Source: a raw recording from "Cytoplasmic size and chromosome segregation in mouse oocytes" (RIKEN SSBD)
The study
The authors artificially halve or double the cytoplasm of mouse oocytes, film controls alongside, and ask whether cytoplasmic size matters for the acentrosomal spindle and for chromosome segregation in meiosis I.

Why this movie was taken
It is one of many recordings in the collection, made to follow spindle and chromosomes in oocytes of different cytoplasmic size. The file name points to Figure 1C, but whether this oocyte is halved, doubled or control was not recorded. Nobody chose it for what it shows, so it may be uneventful. Left: confocal fluorescence, a maximum projection of 11 planes 4 µm apart, so depth is lost. The archive names no markers; green (EGFP) is probably spindle microtubules and magenta (mCherry) probably chromosomes, both inferred. Right: transmitted light, middle plane only. Scale 0.119 µm per pixel; field 53 µm. There are 162 frames, about 5.17 min apart, from 0 to 832 min; 38 are missing and black. The stage at the first frame is not recorded. Jumps of the whole field are probably the microscope re-centring. Images are smoothed, with gamma 0.8 and one fixed contrast per channel; a weak channel can show mostly background, and bleaching is uncorrected.

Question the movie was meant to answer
How do the spindle and chromosomes behave over time in this oocyte, and does that depend on cytoplasmic size?

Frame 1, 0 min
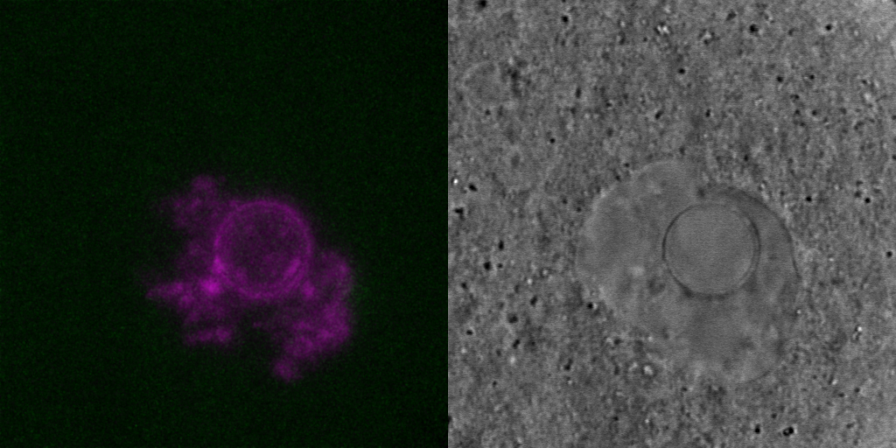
This mouse oocyte is still arrested in, or only just leaving, prophase of meiosis I, with its germinal vesicle (the large nucleus) present. In transmitted light the nucleus is a smooth region about 26 µm across, excluding the granular cytoplasm and holding one round nucleolus of about 11 µm. The probable chromosome marker outlines the nucleolus and fills irregular clumps around it. This is the surrounded-nucleolus arrangement, which in other work marks fully grown, largely transcriptionally silent oocytes able to resume meiosis. The probable microtubule marker is diffuse apart from one weak patch against the nuclear flank, perhaps an acentriolar microtubule-organizing centre; no spindle is visible. The nuclear outline is indented rather than circular, which may reflect cytoskeletal forces on the envelope or approaching breakdown; one frame cannot tell.

Normally, Cdk1 activation dissolves the envelope and the chromatin condenses into 20 bivalents. Lacking centrioles, the oocyte nucleates microtubules from many acentriolar organizing centres and around chromosomes, sorts them into a bipolar spindle over hours, moves it to the cortex by actin, and extrudes a polar body. The experiment asks whether cytoplasmic volume, which sets the supply of spindle components and dilutes nucleus-derived factors, alters spindle assembly and chromosome segregation. The cell edge lies outside the field, so this oocyte's size cannot be judged here.

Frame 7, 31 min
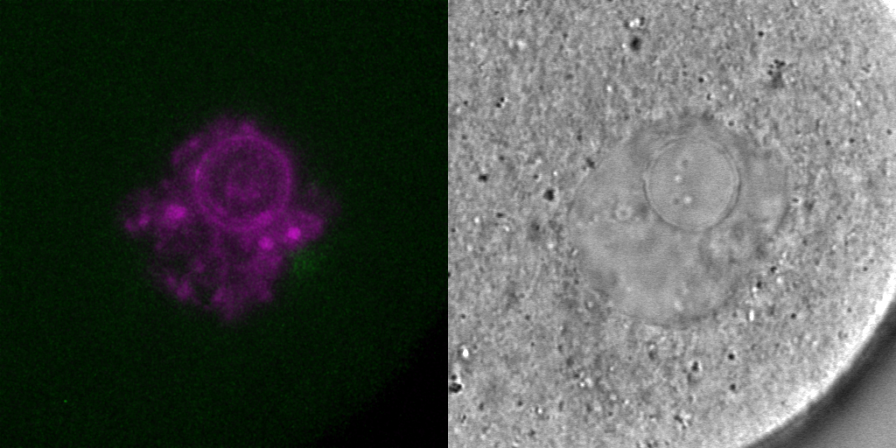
The oocyte still has an intact germinal vesicle after 31 min and shows no lasting sign of resuming meiosis. The smooth nuclear territory remains about 25 µm across and excludes cytoplasmic granules, and the nucleolus remains about 11 µm wide; its changing contrast is mainly focus. The probable chromosome marker still rings the nucleolus, and bright foci stand out from the clumps as early as 5 min. They change place from frame to frame without becoming separate bodies, so chromocentres moving or turning in projection explain them better than condensation.

The weak patch of the probable microtubule marker persists just outside the nucleus, beside its chromatin-rich flank, and is clearer by 31 min. It is probably a perinuclear acentriolar microtubule-organizing centre; in other mouse oocytes these are decondensed by PLK1 and then stretched by dynein along the nuclear envelope (PMC4501430). No spindle is present. The nuclear outline changes shape repeatedly and ends rounder, so the earlier indentation was not a sign of imminent breakdown; cytoskeletal pushing may cause it. Part of the cell edge is now visible, but too little to assign the size group securely.

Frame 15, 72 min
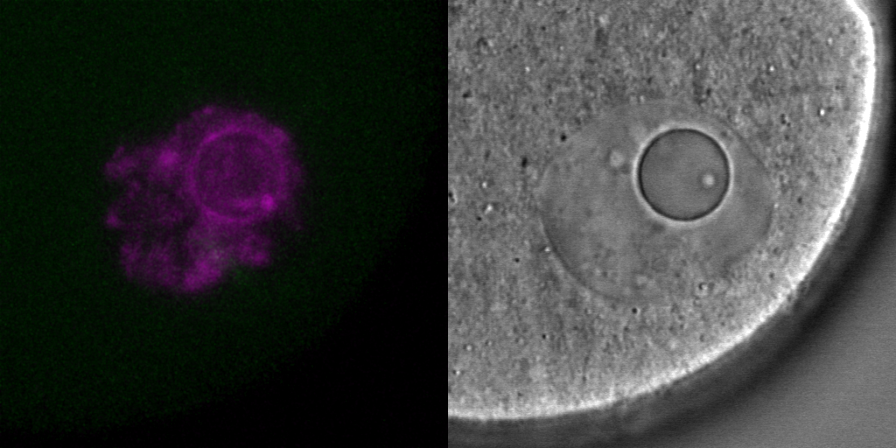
The oocyte remains in prophase of meiosis I at 72 min: its nuclear envelope still excludes cytoplasmic granules, and the 11 µm nucleolus has not begun to dissolve. The chromatin stays around the nucleolus and in irregular clumps, with foci that brighten, shift and fade without becoming separate bivalents.

The nuclear outline keeps deforming, and at 67 min a lobe of chromatin bulges out but is gone by 72 min. In other mouse oocytes, actin- and microtubule-driven cytoplasmic forces agitate the nucleus this way, so they probably act here.

The probable microtubule patch is strongest near 36 min, then overlaps a notch in the chromatin and fades to about half its contrast. The organizing centre may sit in an envelope fold, or above or below the nucleus; it has neither spread nor begun a spindle.

The nucleus lies closer to the cell edge: its centre is about 20 µm from the nearest edge, against 27 µm at 31 min, with most of the change by 52 min. Cytoplasmic forces may be moving it off centre, although the cell rolling beneath the objective would look the same.

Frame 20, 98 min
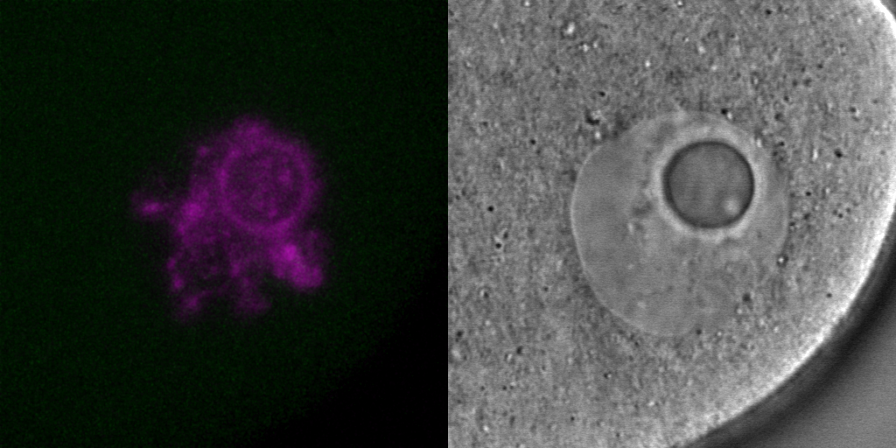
The oocyte is still in prophase of meiosis I: its germinal vesicle, about 26 µm across, keeps granules out, and the nucleolus remains whole at about 11 µm. The envelope has therefore not broken down.

Within the nucleus, the chromatin becomes coarser and more open. Clumps draw apart, leaving clearer gaps, with one dense mass near the nucleolus on the cortex-facing flank and a narrow projection reaching the opposite nuclear edge. This could be early condensation, but chromatin rotating in projection would look similar, no separate bivalents are resolved, and earlier foci proved transient.

The cortex-facing flank stays indented, so cytoplasmic forces probably still deform the envelope there. The nucleus also lies slightly farther from the cell edge than at 72 min, which argues against steady migration toward the cortex.

The faint microtubule patch is no longer distinguishable from background. The earlier organizing-centre interpretation is therefore less secure, although a weak centre could have dimmed or left the imaged planes. No spindle assembly has begun.

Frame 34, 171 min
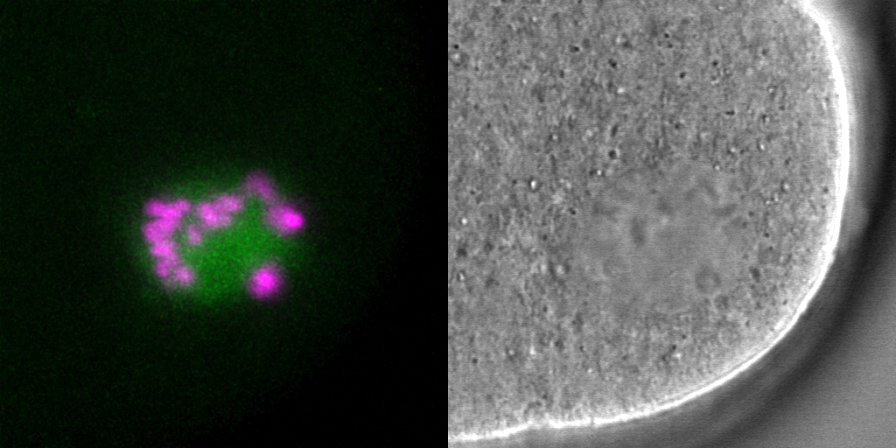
The oocyte has resumed meiosis: its nuclear envelope breaks down between 124 and 129 min, and microtubules then assemble around the chromosomes. At 124 min the nucleus is still whole, but its chromatin has become thread-like, so the coarsening at 98 min was probably early condensation. By 129 min the round nucleolus is gone, the smooth nuclear territory has shrunk and lost its sharp outline, and the chromatin has abruptly brightened; by 134 min it has drawn into a tighter cluster. Rising Cdk1 activity probably drives all these changes.

The probable microtubule marker is barely above background at 140–145 min, clear around the chromosomes at 160 min, and stronger at 171 min. Chromosome-derived Ran-GTP and acentriolar organizing centres probably promote this growth, although neither is resolved.

By 171 min the chromosomes lie mostly around the edge of a microtubule mass, which probably pushes them outward. This is early prometaphase: no bipolar axis or metaphase plate exists yet. The mass occupies a granule-poor zone, so it probably excludes organelles.

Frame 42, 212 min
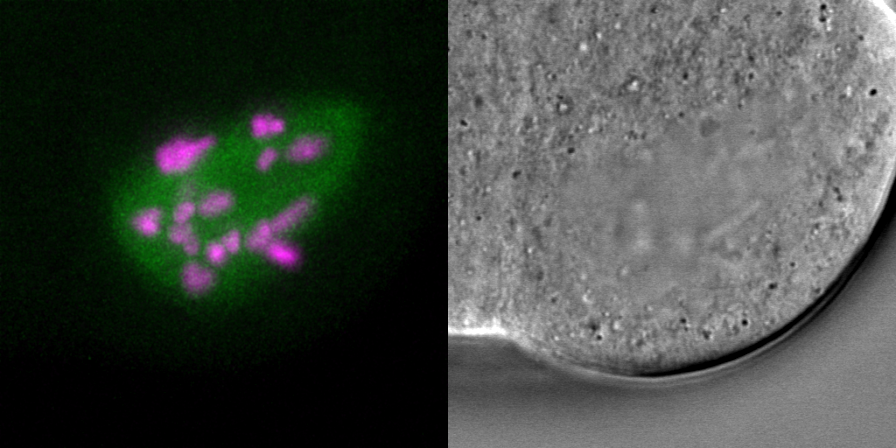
The oocyte is turning its microtubule ball into an elongated, probably bipolarising spindle. At 171 min the mass was roughly 20 by 17 µm; by 212 min it is about 35 by 20 µm, with most lengthening after 186 min. In other mouse oocytes, kinesin-5 sliding and motor-driven sorting of antiparallel microtubules do this, so they probably act here. The ends remain broad, without focused poles.

The chromosomes spread around the whole mass by 186 min, then clear from its more cortex-facing end by 196 min and occupy mainly its two flanks. This resembles the prometaphase belt described in other oocytes and supports outward pushing. No metaphase plate exists. One chromosome body becomes a rod parallel to the long axis from 196 min, also visible in transmitted light at 212 min; it is probably a bivalent stretched by microtubule forces, but attachment is unproven.

The granule-poor zone grows with the spindle, strengthening organelle exclusion. The cell edge acquires a notch of uncertain cause; migration and size group remain unclear.

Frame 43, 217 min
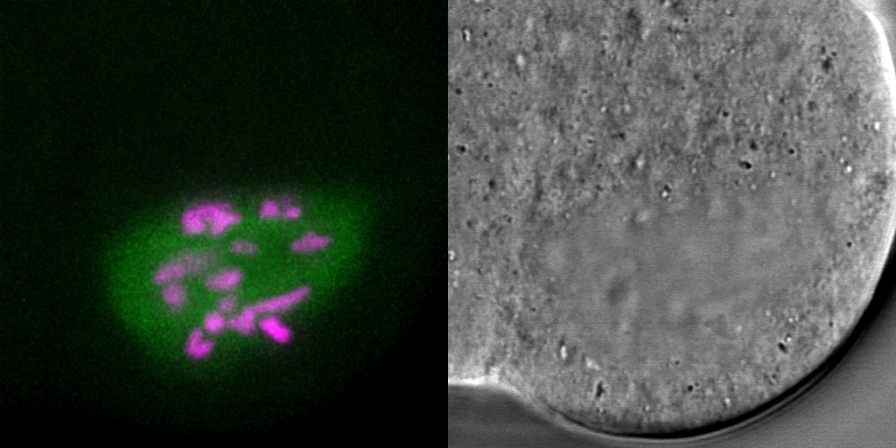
The oocyte remains in prometaphase, and its chromosomes are rearranging around a spindle of nearly constant length, about 33–35 µm. Spindle and cell edge shift together, so most of the apparent displacement is the field moving, not spindle migration.

Chromosome positions and shapes change within five minutes. The rod is again thin and straight, at about 8 µm long, as it was at 207 min before blurring at 212 min, and it has stayed within about 10° of the spindle's long axis as the whole spindle turned. This is consistent with a bivalent pulled toward both ends; its changing sharpness is probably focus or tilt rather than new tension. The dense mass on the far flank opens into an arch, and a hooked body appears on the near flank. These may be overlapping or looped bivalents turning as microtubules push and pull them; attachments are not visible.

The two flanks lie slightly closer together, roughly 19 rather than 22 µm across, but rotation could cause this. Chromosomes still spread along the spindle, with no metaphase plate, and its ends remain broad, so congression is far from complete.

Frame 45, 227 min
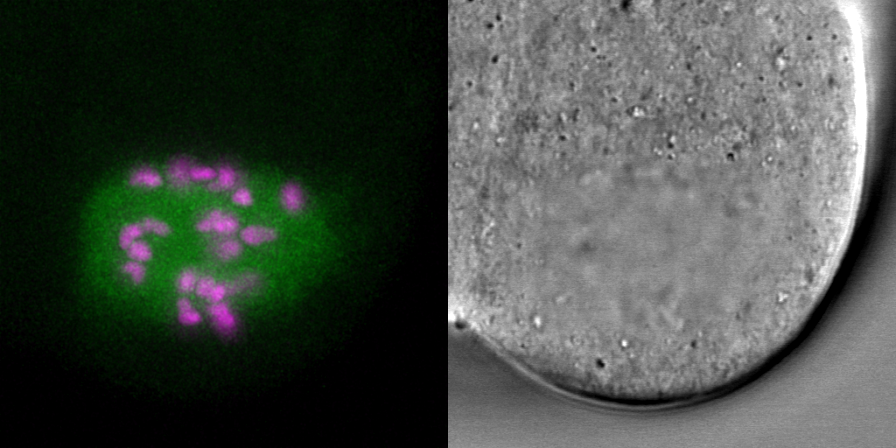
The oocyte is still in prometaphase, with its bivalents moving around a spindle that is neither lengthening nor forming a metaphase plate. The spindle remains roughly 30 µm long, and its bivalents still occupy about 20 µm of that length.

Within ten minutes the chromosomes have regrouped into a row along the far flank, a curved group near the broader end, a central cluster and a compact cluster on the near flank. The long rod is no longer distinct, leaving at most a faint streak beside the near-flank cluster. If it was a stretched bivalent, it has probably relaxed or tilted out of the image plane, so lasting attachment to both ends is not supported. Unstable, repeatedly corrected attachments, known from other mouse oocytes, could explain this reshuffling.

The microtubule mass tapers toward its chromosome-free end, and its long axis appears slightly turned, which may be early pole focusing and spindle rotation. Cell edge and spindle shift together, so migration remains unproven.

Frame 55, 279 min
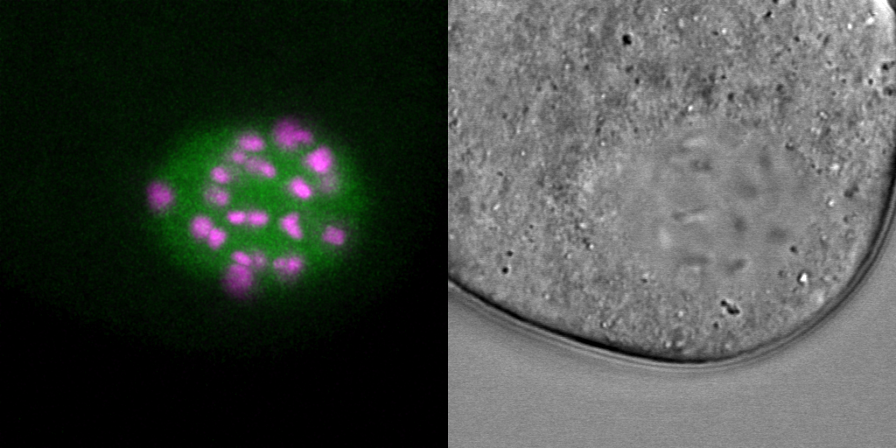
The oocyte remains in prometaphase, its bivalents still circulating around the spindle nearly 2.5 h after nuclear envelope breakdown. By 238–243 min they surround a largely chromosome-free microtubule core, as expected if microtubules hold them at the spindle surface. At 264 min many form an oblique band that leaves a bright, chromosome-free end nearest the cortex. Several remain toward the other end, so the partial band is not a metaphase plate.

By 279 min the spindle has shortened in projection from about 30 to 26 µm, and the bivalents spread over most of it, with one lying apart at the end away from the cortex. Many also come into focus together in transmitted light. The spindle has probably tilted toward the optical axis, so its belt is seen more nearly face-on; true shortening or renewed chromosome scattering remains possible. Several bodies are two-lobed, compatible with bivalents whose homologues remain joined. The spindle stays roughly 8–10 µm from the visible cell edge, so cortical migration is still not evident.

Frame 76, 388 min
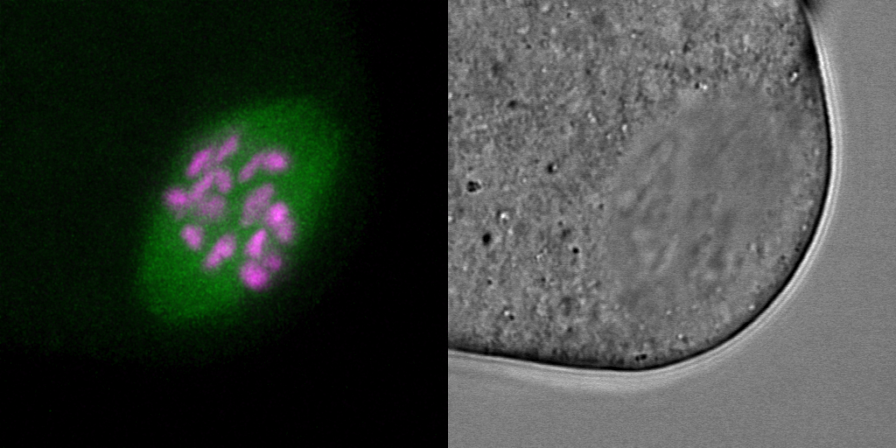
The oocyte is in late prometaphase, over 4 h after nuclear envelope breakdown, gathering its bivalents toward the middle of a clearly bipolar spindle. Congression is not steady. At 300 min most bivalents form a band about 14 µm deep with one left near a pole, but they spread again by 315–351 min, and stragglers lie off the band as late as 372 min. By 388 min none do: all resolved bodies occupy the central 15 µm of a roughly 34 µm spindle, leaving both ends chromosome-free.

Many bivalents are now elongated parallel to the spindle axis, as expected if kinetochores of paired homologues are pulled toward opposite poles. Tension is inferred, and no tight plate exists. The two groups lie side by side across the axis, so this is a belt, not anaphase.

Between 351 and 388 min the spindle turns by about 35°, ending roughly parallel to the nearby cortex. Its centre also creeps closer to the cell edge, from about 17 to 14 µm since 279 min. Turning about the centre would not change that distance, so slow migration, probably actin-driven, fits; a change in cell shape could contribute.

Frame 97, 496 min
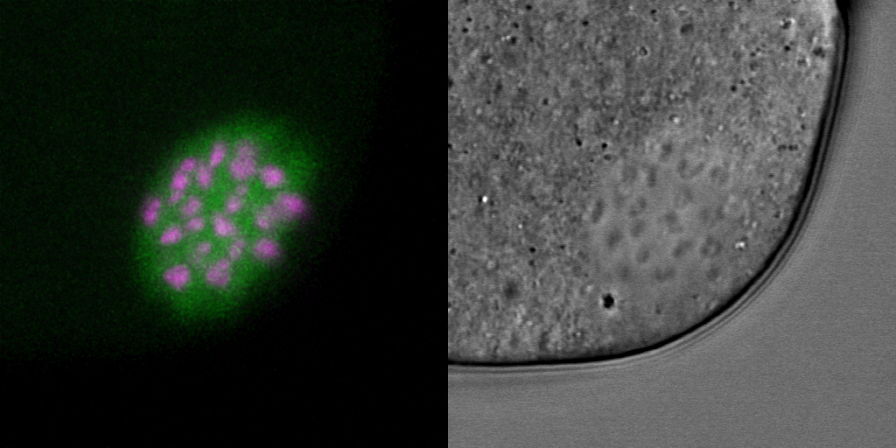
The oocyte tightens its bivalents into a metaphase-like plate and shows no anaphase about 6 h after nuclear envelope breakdown. From 403 to 475 min the spindle stays about 34–37 µm long with chromosome-free ends. The belt is about 14 µm deep until 434 min, then narrows to 8–9 µm by 455–465 min, its tightest so far, and looks deeper again at 475 min. Many bivalents stretch parallel to its axis, one streak reaching about 8 µm at 444 min, though it may be two overlapping bodies. Their alignment strengthens the case for bipolar tension, and the narrowing suggests congression is nearly complete.

By 496 min the spindle measures only about 25 by 18 µm, and its bivalents have become short, well-spaced bodies, many sharply in focus together in the single transmitted-light plane. The spindle has most likely tilted toward the optical axis, showing the belt nearly face-on; collapse or renewed scattering fits less well. About 20 bodies are visible, consistent with 20 unseparated bivalents. The spindle keeps approaching the cortex, its centre moving from about 14 to 12 µm from the cell edge and its flank to about 3–4 µm, so slow migration continues.

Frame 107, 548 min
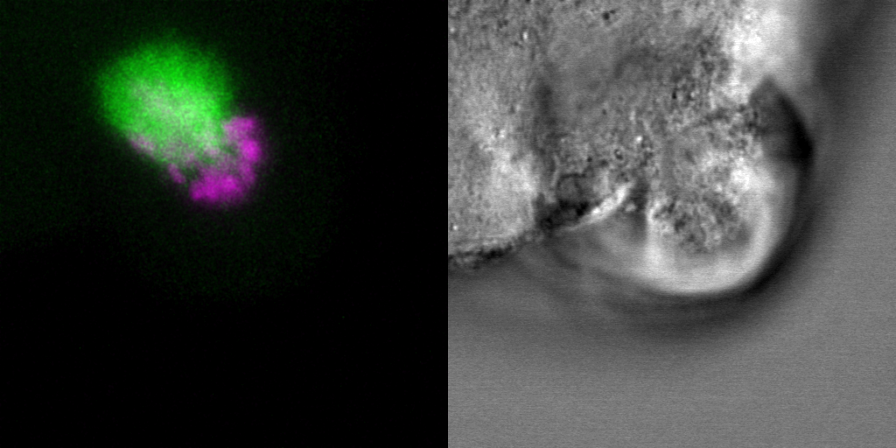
The oocyte has entered anaphase I, roughly 6.4–6.7 h after nuclear envelope breakdown, and is beginning to push out what is probably the first polar body. Through 512 min about 20 well-spaced bodies still form the face-on belt, supporting the tilt interpretation. By 527 min the spindle holds clearly more and smaller bodies, about 35, in partly overlapping layers, and the cell surface beside it carries a round bulge about 13 µm wide. Separase probably cleaved arm cohesin between these frames, letting homologues part.

By 537 min there are two groups, one within the microtubule mass and one displaced outward to the uneven cell surface. By 548 min the outer set has compacted into an arc beside a rounded bulge about 20 µm wide, as expected when chromosomes cluster near a pole. The probable microtubule marker brightens strongly from 537 min in a mass lying inward, overlapping the faint inner set; it may be a central spindle seen obliquely. Cortical actomyosin probably drives the bulge, but closure is not visible. Small bodies beside the mass could be laggards or projected inner chromosomes, so equal segregation cannot be judged.

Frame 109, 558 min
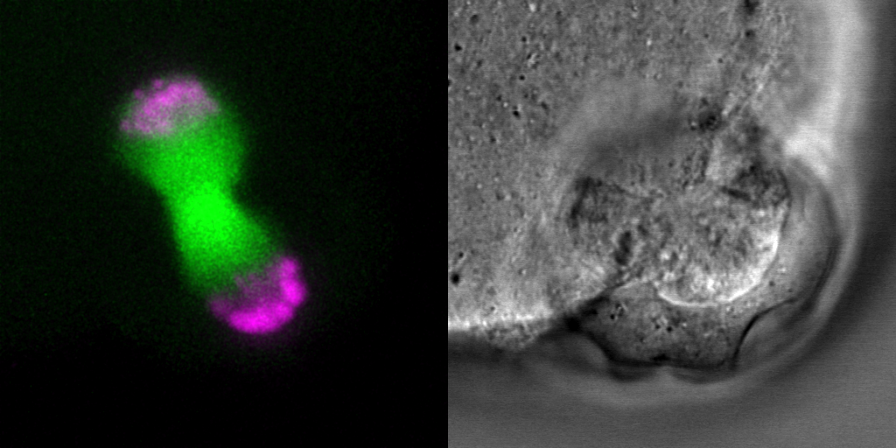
The oocyte is in late anaphase I to early telophase, with two homologue sets at opposite ends of a spindle that is narrowing at its middle. The sets' centres lie about 25 µm apart, versus roughly 11 µm at 548 min. The spindle has probably tilted back into the image plane, so that gain combines true separation with rotation.

The probable microtubule marker is brightest at a waist about 7 µm wide, confirming the central spindle suspected earlier. There, overlapping antiparallel microtubules are probably being bundled (PRC1 and kinesins in other cells) and squeezed by an actomyosin ring. The waist lies near the neck of the enlarged protrusion, and the outer set sits inside it, so this is first polar body extrusion; closure is not shown. The scalloped outer outline may reflect membrane blebbing.

No chromosome is resolved in the midzone, so the earlier possible laggards have probably joined a set. The inner set is dimmer, perhaps because it lies deeper, and equal segregation remains unproven.

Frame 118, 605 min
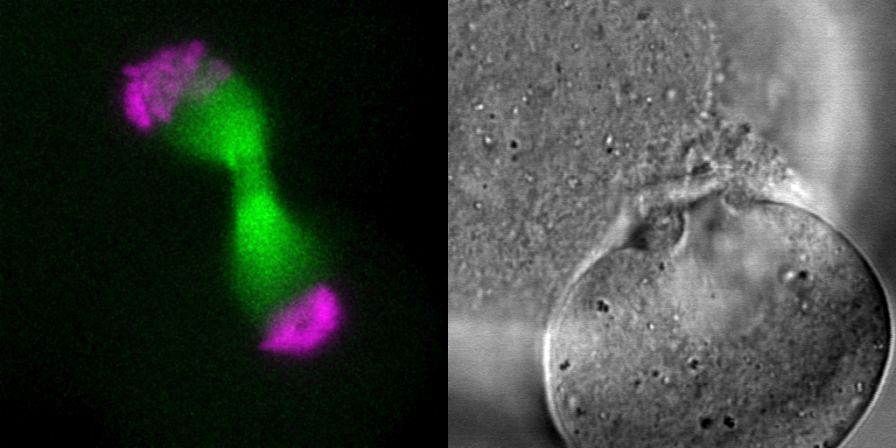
The oocyte is in telophase I, and a furrow is pinching off the first polar body. The two homologue sets move from about 25 to 30 µm apart by 574 min, then only to about 32 µm by 605 min, so most separation came early. Tilt may account for part of it.

The microtubule waist narrows from about 7 to 4 µm, and by 605 min it meets a tight neck between oocyte and protrusion. An actomyosin ring is probably compressing the central spindle into a midbody. At 599 min a dim band crosses the waist, perhaps because dense midbody material excludes the marker. Microtubules still span it, so abscission is not shown.

The protrusion's lobed surface becomes smooth and round by 599 min, probably as cortical tension evens out. At about 41 µm across, it is unusually large. A spindle lying deep could explain this; in other mouse oocytes, slow-moving spindles furrow deep and lose asymmetry (PMC7341875). A reduced oocyte is possible but not indicated: before envelope breakdown the visible rim curved like a cell about 80 µm across.

Both chromosome sets remain compact, with no visible laggard, although counts are unresolved.

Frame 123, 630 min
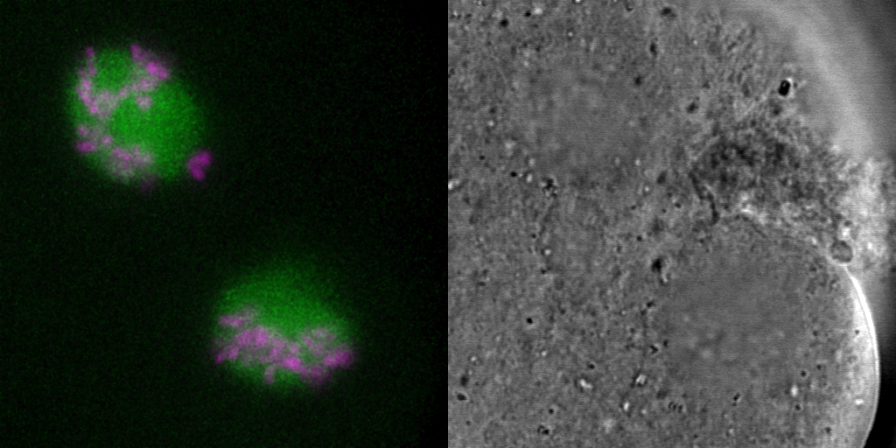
The oocyte dismantles its central spindle and moves straight toward meiosis II, but the furrow has probably regressed. The microtubule bridge thins almost to a point at 615 min and parts at 620 min, leaving two tapered tips about 4 µm apart. By 630 min each half is a rounded mass about 15–17 µm across. Severing alone does not prove abscission. Granular cytoplasm now runs from the oocyte into the protrusion, with only a rough, folded cleft on the outer side, so the closing neck described at 605 min probably never sealed. The protrusion swinging over the oocyte could mimic this in a single plane.

Both compact chromosome sets loosen from 615 min into separate small bodies around their microtubules, with no sign of nuclear re-formation. Rising Cdk1 activity is probably starting two meiosis II spindles, each in its own granule-poor zone. One small body lies apart from the inner set, perhaps a misplaced chromosome. Equal segregation remains unproven.

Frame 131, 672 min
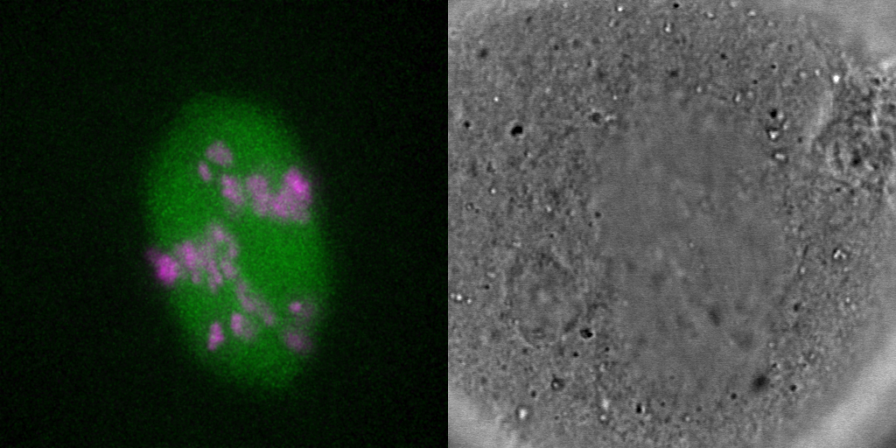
The oocyte has lost its first polar body: both chromosome sets now share one cytoplasm, and their two meiosis II spindles have fused. Each microtubule mass lengthens to about 28 µm by 636 min. Their tips nearly touch at 646 min and join at 651 min across a waist. By 667 min they form one ovoid, which shortens from about 40 to 36 µm by 672 min.

One continuous granule-poor zone argues against mere overlap in projection. The cleft still visible at 651 min is gone, apart from a rough surface patch, and the cell is round, confirming furrow regression. Motors such as kinesin-5 and dynein probably crosslink and merge the microtubule arrays.

The chromosomes keep two main groups plus scattered bodies, with no shared plate. The stray body beside the inner spindle is no longer isolated, so it may have been recaptured. Retaining both sets would double the egg's chromosome content. Only part of the rim is visible, and the imaged plane may miss the cell's equator, so the cell's size still cannot be assigned.

